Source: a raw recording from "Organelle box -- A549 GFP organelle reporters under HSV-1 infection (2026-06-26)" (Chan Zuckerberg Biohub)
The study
Live A549 human lung adenocarcinoma cells, each well carrying one GFP-tagged organelle marker, are filmed uninfected or with mCherry-tagged herpes simplex virus 1 (HSV-1) added at MOI 3.

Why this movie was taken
It is one of 32 infected fields (wells B1, C1) filmed with this marker, alongside 9 uninfected fields (well A1); it was not chosen for its content. This field is from infected well B1. Four panels show the same field. Top left: GFP-tagged NPM1, a nucleolus marker (maximum projection, which may not span the cells' whole depth). Top right: label-free phase, reconstructed from brightfield, one plane. Bottom left: the virus's mCherry, which reports infected cells by filling them, one plane. Bottom right: Hoechst (DNA), one plane. Spinning-disk confocal, 0.352 µm per pixel. Seven frames, at 0, 3, 6, 9, 12, 15 and 18 h after virus addition; cells can move, divide or detach unseen between frames. Fluorescence has fixed contrast and gamma 0.7, and the brightest parts can saturate. There is no correction for bleaching, drift or focus. Fields of one well may overlap.

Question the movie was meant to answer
Do the NPM1 signal, DNA staining, cell shape and viral mCherry change over 18 h after virus addition, and if so when and in which cells?

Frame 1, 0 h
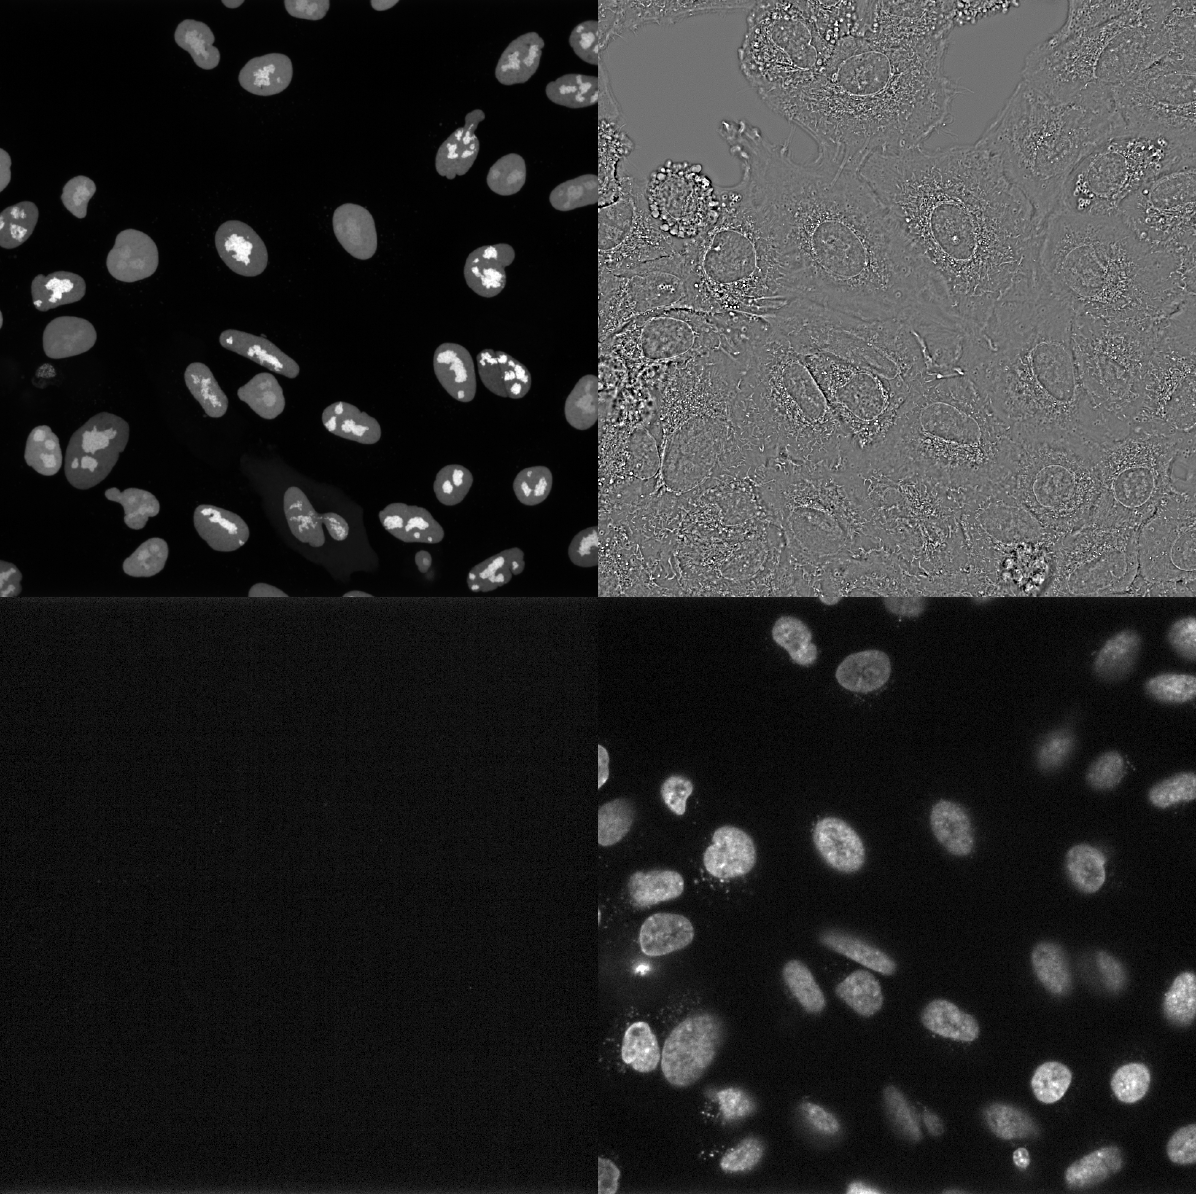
These A549 lung carcinoma cells carry GFP-tagged NPM1, a protein that helps build the nucleolus's outer granular layer, where ribosomal subunits are assembled. NPM1 normally shuttles between nucleolus and nucleoplasm and concentrates in the nucleolus while rRNA is being made, so its distribution reports nucleolar activity and integrity. HSV-1 replicates its DNA in the nucleus, and in other work its replication compartments displace host chromatin and its infection redistributes NPM1 and other nucleolar proteins (PMC3019417). The experiment asks whether NPM1, chromatin and cell shape change as viral mCherry appears.

At 0 h infection has not yet reached reporter expression: no cell shows mCherry above background. Most cells are flat and spread, with oval nuclei and finely textured DNA. Many hold NPM1 in bright, irregular, lobed nucleoli, as expected for active ribosome production. The population is already mixed, however. Several nuclei have mostly diffuse NPM1 with only faint, rounded nucleoli. Uninfected fields also contain nuclei with faint nucleoli, so this is probably a pre-existing cell state, perhaps low rRNA synthesis or nucleolar stress, rather than an effect of virus. One cell has two nuclei joined by a thin strand, granular nucleoli and weak GFP throughout its cytoplasm; uninfected daughter pairs look similar, so it has probably just divided. A few rounded, granular cells and a small, condensed, DNA-bright body suggest some background death. Later diffuse NPM1 alone therefore cannot identify infection.

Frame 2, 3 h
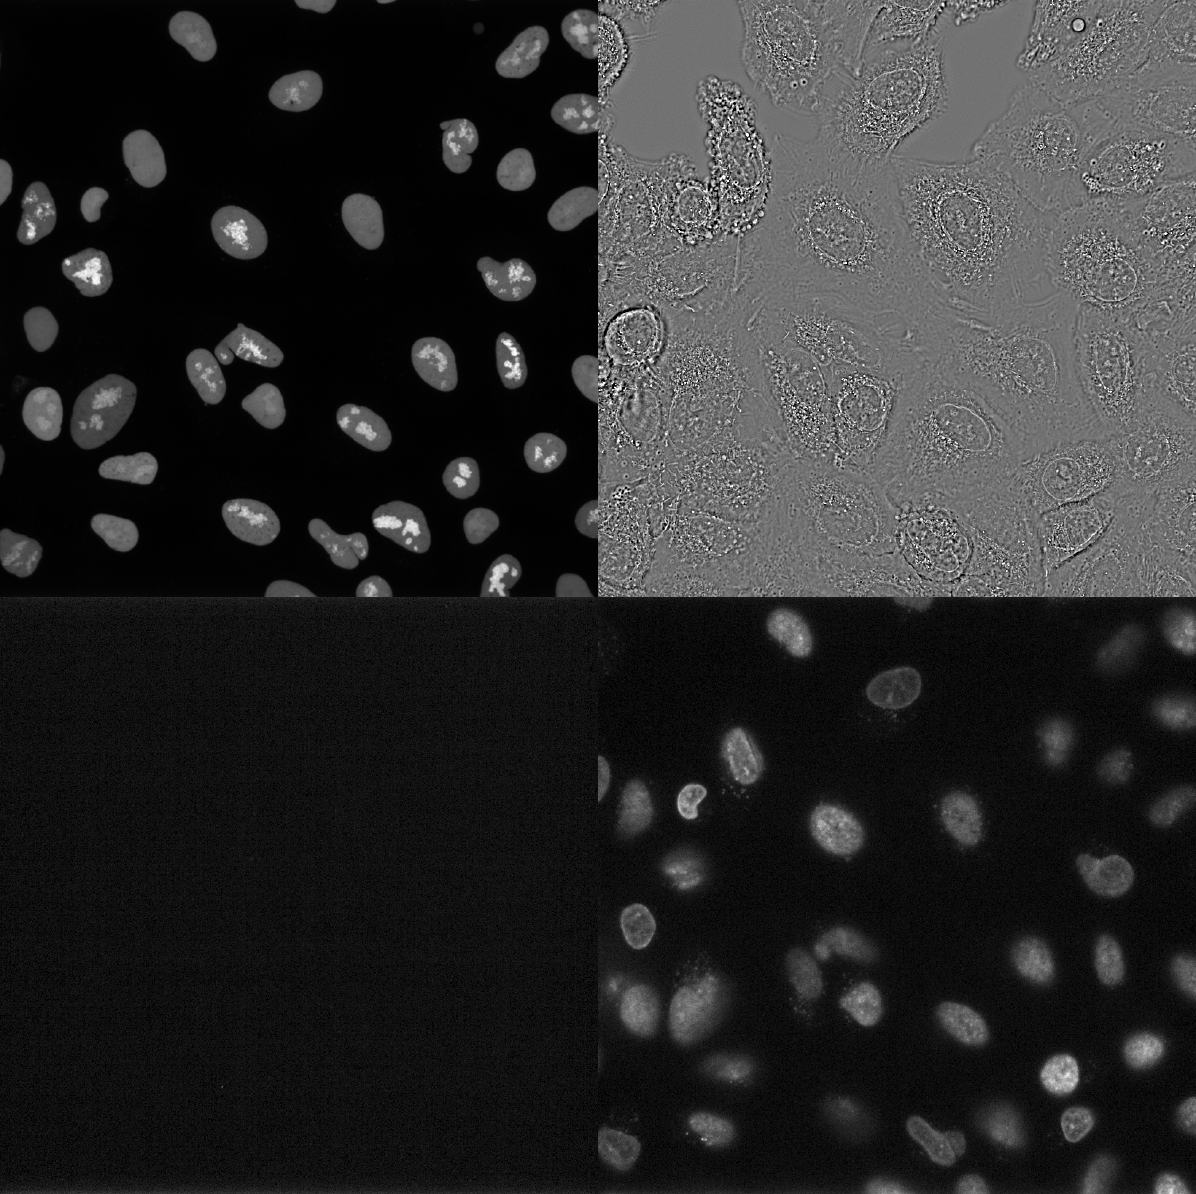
NPM1 is loosening from the nucleoli before any viral reporter appears. Many nucleoli that were compact at 0 h are now ragged clusters of small granules, as in the central nucleus and the large one at left, and their contrast against the nucleoplasm has dropped by about a quarter. Several already diffuse nuclei have lost their last faint nucleoli, so largely diffuse nuclei rise from fewer than a tenth to over a quarter. Some nuclei keep dense lobes, so the response varies between cells.

Uninfected fields filmed the same way keep compact nucleoli and gain few diffuse nuclei over these 3 h, which points to the virus rather than Hoechst or imaging stress, although they come from one well. Early viral proteins are the likely agents; in other work UL24 alone redistributes NPM1 (PMC3019417), and reduced rRNA synthesis could contribute.

A few nucleoplasms contain small spots that exclude NPM1. These could be early viral replication sites, but uninfected nuclei have similar spots, so ordinary nuclear bodies suffice.

mCherry remains at background, so infected cells cannot be identified yet. Most cells stay spread. Hoechst shows stronger nuclear rims in a few nuclei, but uneven focus prevents reading this as chromatin movement. The bilobed cell, if correctly followed, has lost its cytoplasmic GFP, as expected if NPM1 is reimported after division.

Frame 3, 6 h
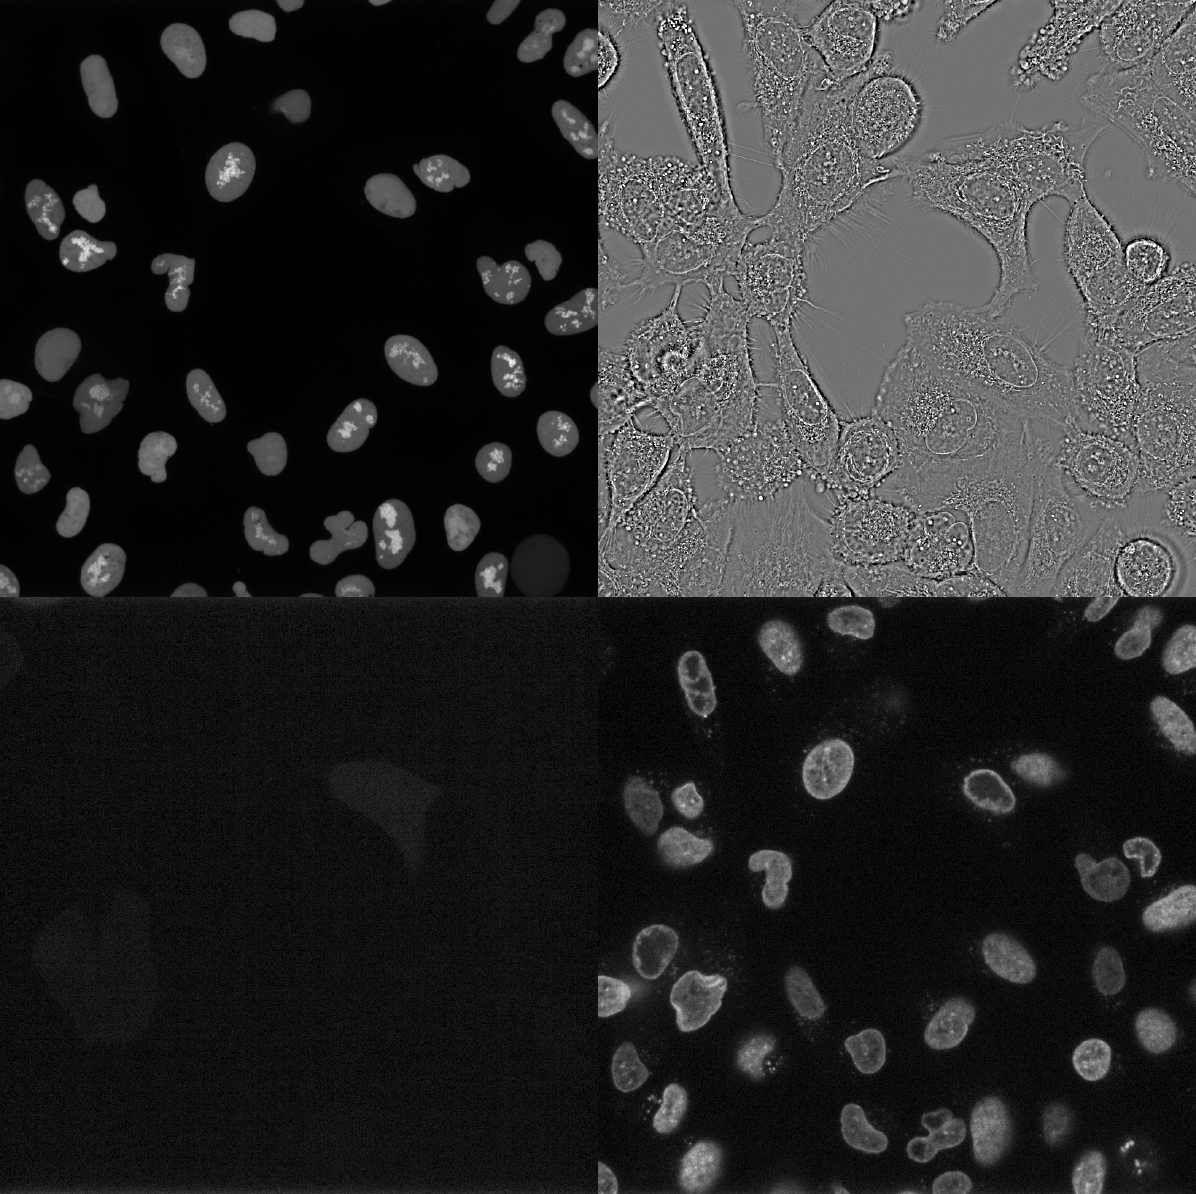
Viral reporter expression is now detectable: mCherry faintly fills one tapered cell, a small patch at left that may be more than one cell, and cells cut off by the field's upper-left edge. The tapered cell's nucleus has diffuse NPM1 and DNA pushed into a thin rim around a hollow interior, as does one nucleus in the patch. Expanding viral replication compartments probably displace this chromatin; in Vero cells large compartments form and push chromatin outward from about 4 h (PMC6832731). Both nuclei, if followed correctly, already had diffuse NPM1 at 3 h, so their nucleolar state preceded visible mCherry.

Other diffuse nuclei show DNA rims without detectable mCherry, so the reporter probably lags nuclear infection. Nucleoli elsewhere are thinning into strands and granules, and a multilobed nucleus has lost nearly all of its own.

Many cells have retracted, leaving gaps and thin fibres, and the bare area has roughly doubled. Uninfected fields instead spread and close their gaps over the same time, so infection probably weakens adhesion. One rounded cell holds NPM1 throughout and DNA in two condensed clumps about 8 µm apart; it is probably dividing, though one plane cannot exclude death.

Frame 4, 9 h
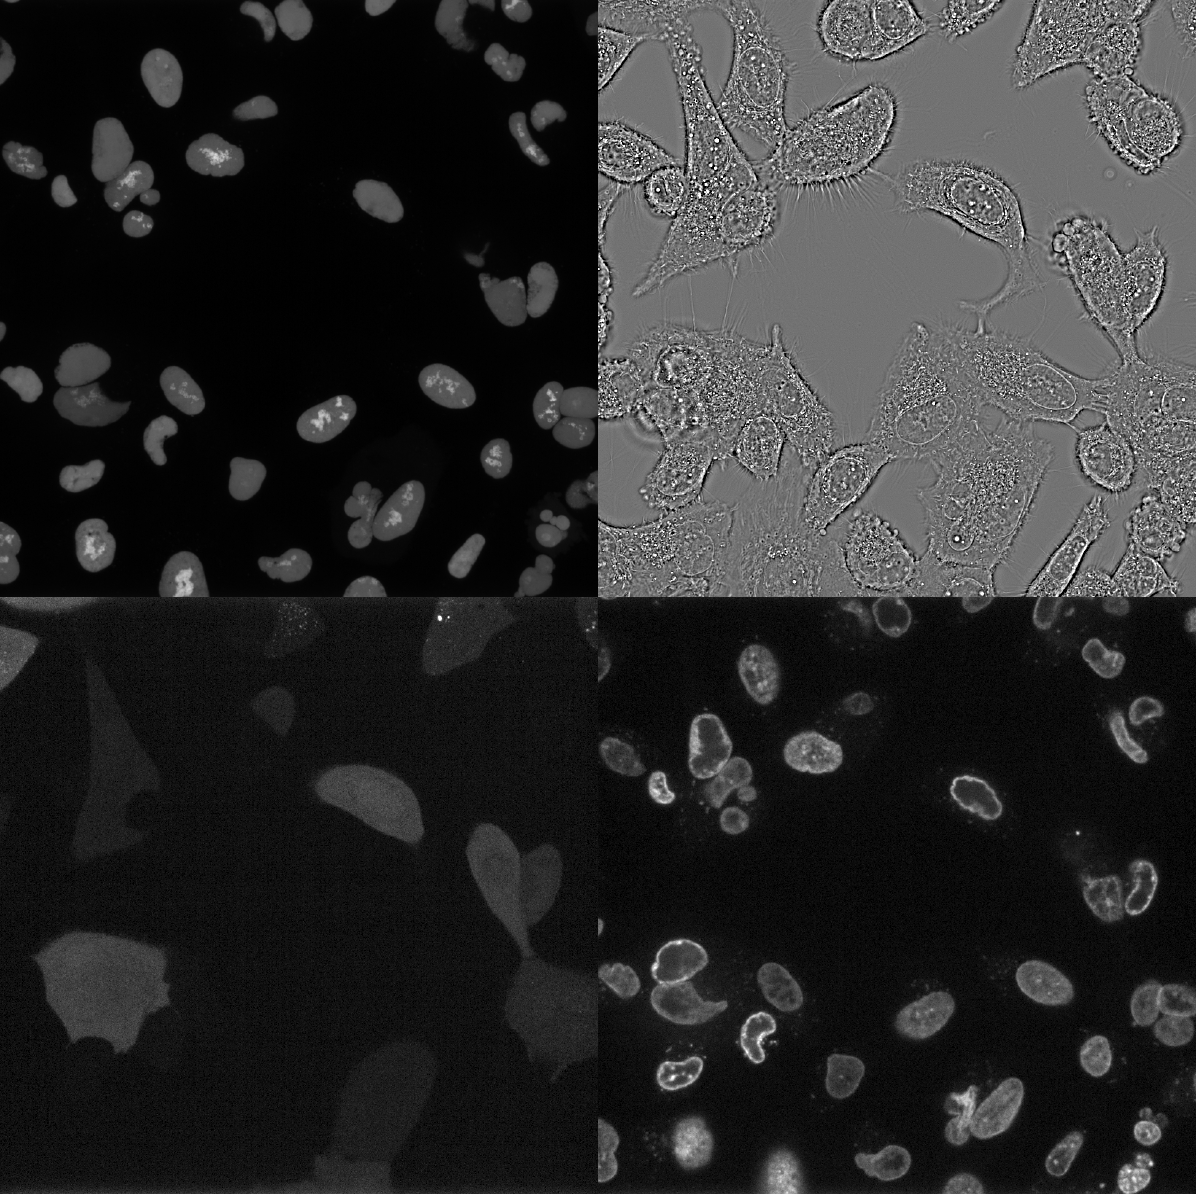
Infection has moved from a few cells to many: mCherry now fills about fourteen cells, counting those cut by the edges. It is brightest in one at the upper-left edge, the polygonal cell at left and the retracted, once-tapered cell, whose DNA is now a beaded peripheral shell. Growing viral replication compartments are probably pushing chromatin against the envelope.

The long cell at upper left, hollow at 6 h without reporter, is now faintly mCherry-positive, supporting a reporter lag. Two smaller diffuse nuclei at lower left have newly sharp DNA rims with little or no mCherry. In the paired cells at right, one nucleus seems to have lost most of its granular nucleoli as mCherry appeared.

NPM1 loss is not strictly tied to mCherry: two dimmer reporter-positive cells, at right and below centre, overlie nuclei that keep nucleoli. Several mCherry-negative cells also retain nucleoli and textured DNA.

Near the 6 h rounded cell's position, small clustered nuclei lie in faint GFP; failed mitosis with micronuclei is likelier than death, if this is that cell.

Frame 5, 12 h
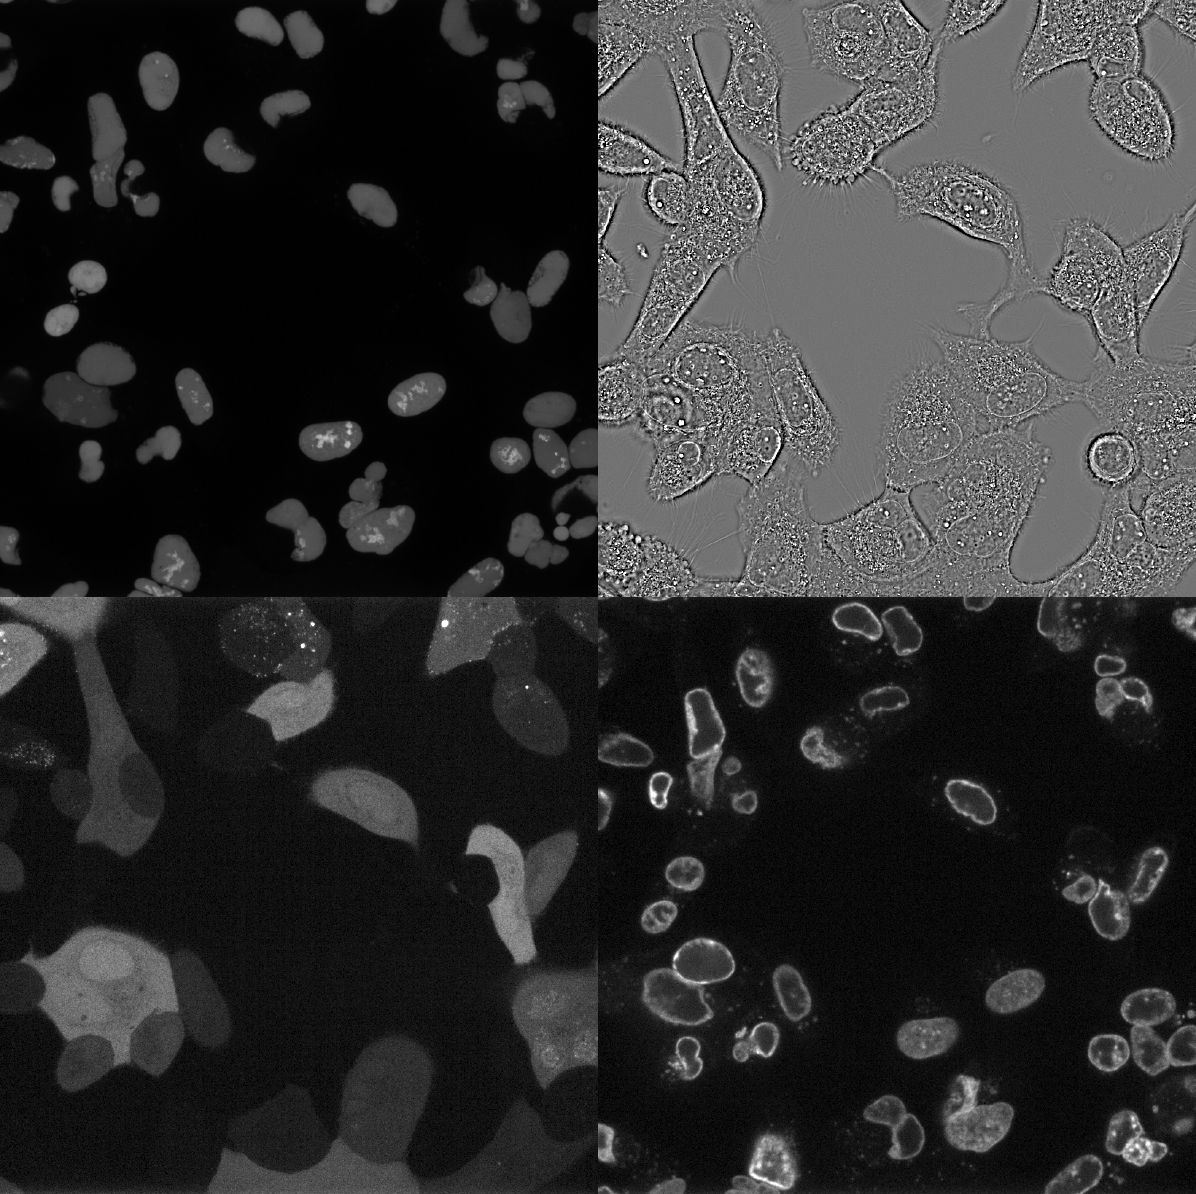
Infection has spread from part of the field to most cells, and nuclear remodelling is following: DNA rims now mark most nuclei. mCherry strengthens in cells already positive at 9 h and appears in many more, including the two small lower-left cells whose DNA rims came first, further support for a reporter lag. In the polygonal cell, mCherry is now also enriched over the hollow upper nucleus. In several other cells mCherry also collects in bright puncta, sparse at 9 h; vesicles or aggregates are possible, and the movie cannot tell which.

Nucleolar loss is catching up in some late responders. Beneath the polygonal cell's signal, the notched nucleus has gone from ragged nucleoli to a few faint NPM1 spots as its DNA moved to the rim. The nucleus to its right shows the same trend as faint mCherry appears. Viral replication compartments probably expand as nucleoli disassemble, though which drives which is unclear.

Two central mCherry-negative nuclei keep bright nucleoli and textured DNA. One reporter-positive cell below them also keeps its nucleoli, so the order differs between cells. Two similar, NPM1-bright small nuclei at left, without mCherry, lie in one elongated outline with small NPM1-positive fragments between them; an incomplete division is likely.

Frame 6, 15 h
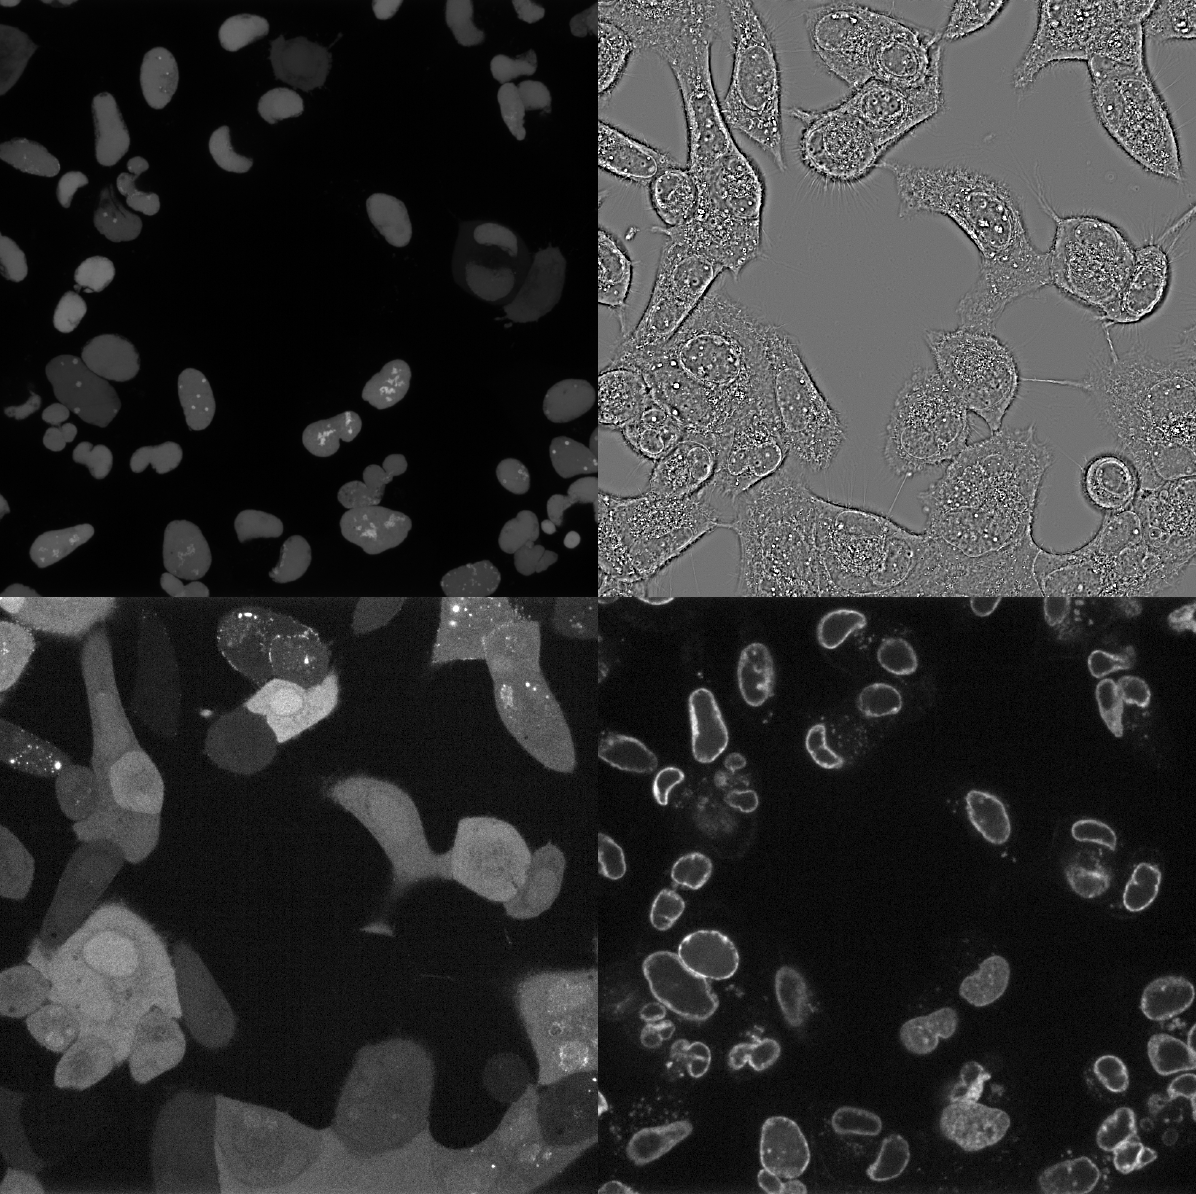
Late infection now threatens nuclear containment as well as nucleolar structure. NPM1 has nearly evened out between nucleus and cytoplasm in two cells whose nuclei were compact at 12 h: a spiky cell at the top and the smaller neighbour of a rounded, strongly mCherry-positive cell at right. It also fills a positive cell at the upper-left edge. The rounded cell has only begun to leak, its nuclei staying several-fold brighter than its cytoplasm. DNA rims persist in the spiky cell and the neighbour, which argues against mitosis. NPM1 is probably leaking through damaged envelopes or dilated nuclear pores, as described late in HSV-1 infection (PMC6584977), although altered transport is possible. Uninfected fields also hold occasional GFP-filled cells, so this sign is not specific to virus.

The rounded cell now contains two nuclei in nearly uniform mCherry, where a bright crescent-shaped cell wrapped a negative neighbour at 12 h. Fusion driven by viral glycoproteins is plausible, but overlap or engulfment could look similar.

Late responders continue to convert. The lower-left large nucleus and a small round cell at right have lost most nucleolar NPM1 and gained DNA rims as faint mCherry appeared. The paired left nuclei now lie within one newly positive outline, so a binucleate cell is likely. The two central negative nuclei still keep nucleoli and textured DNA, consistent with delayed or absent infection.

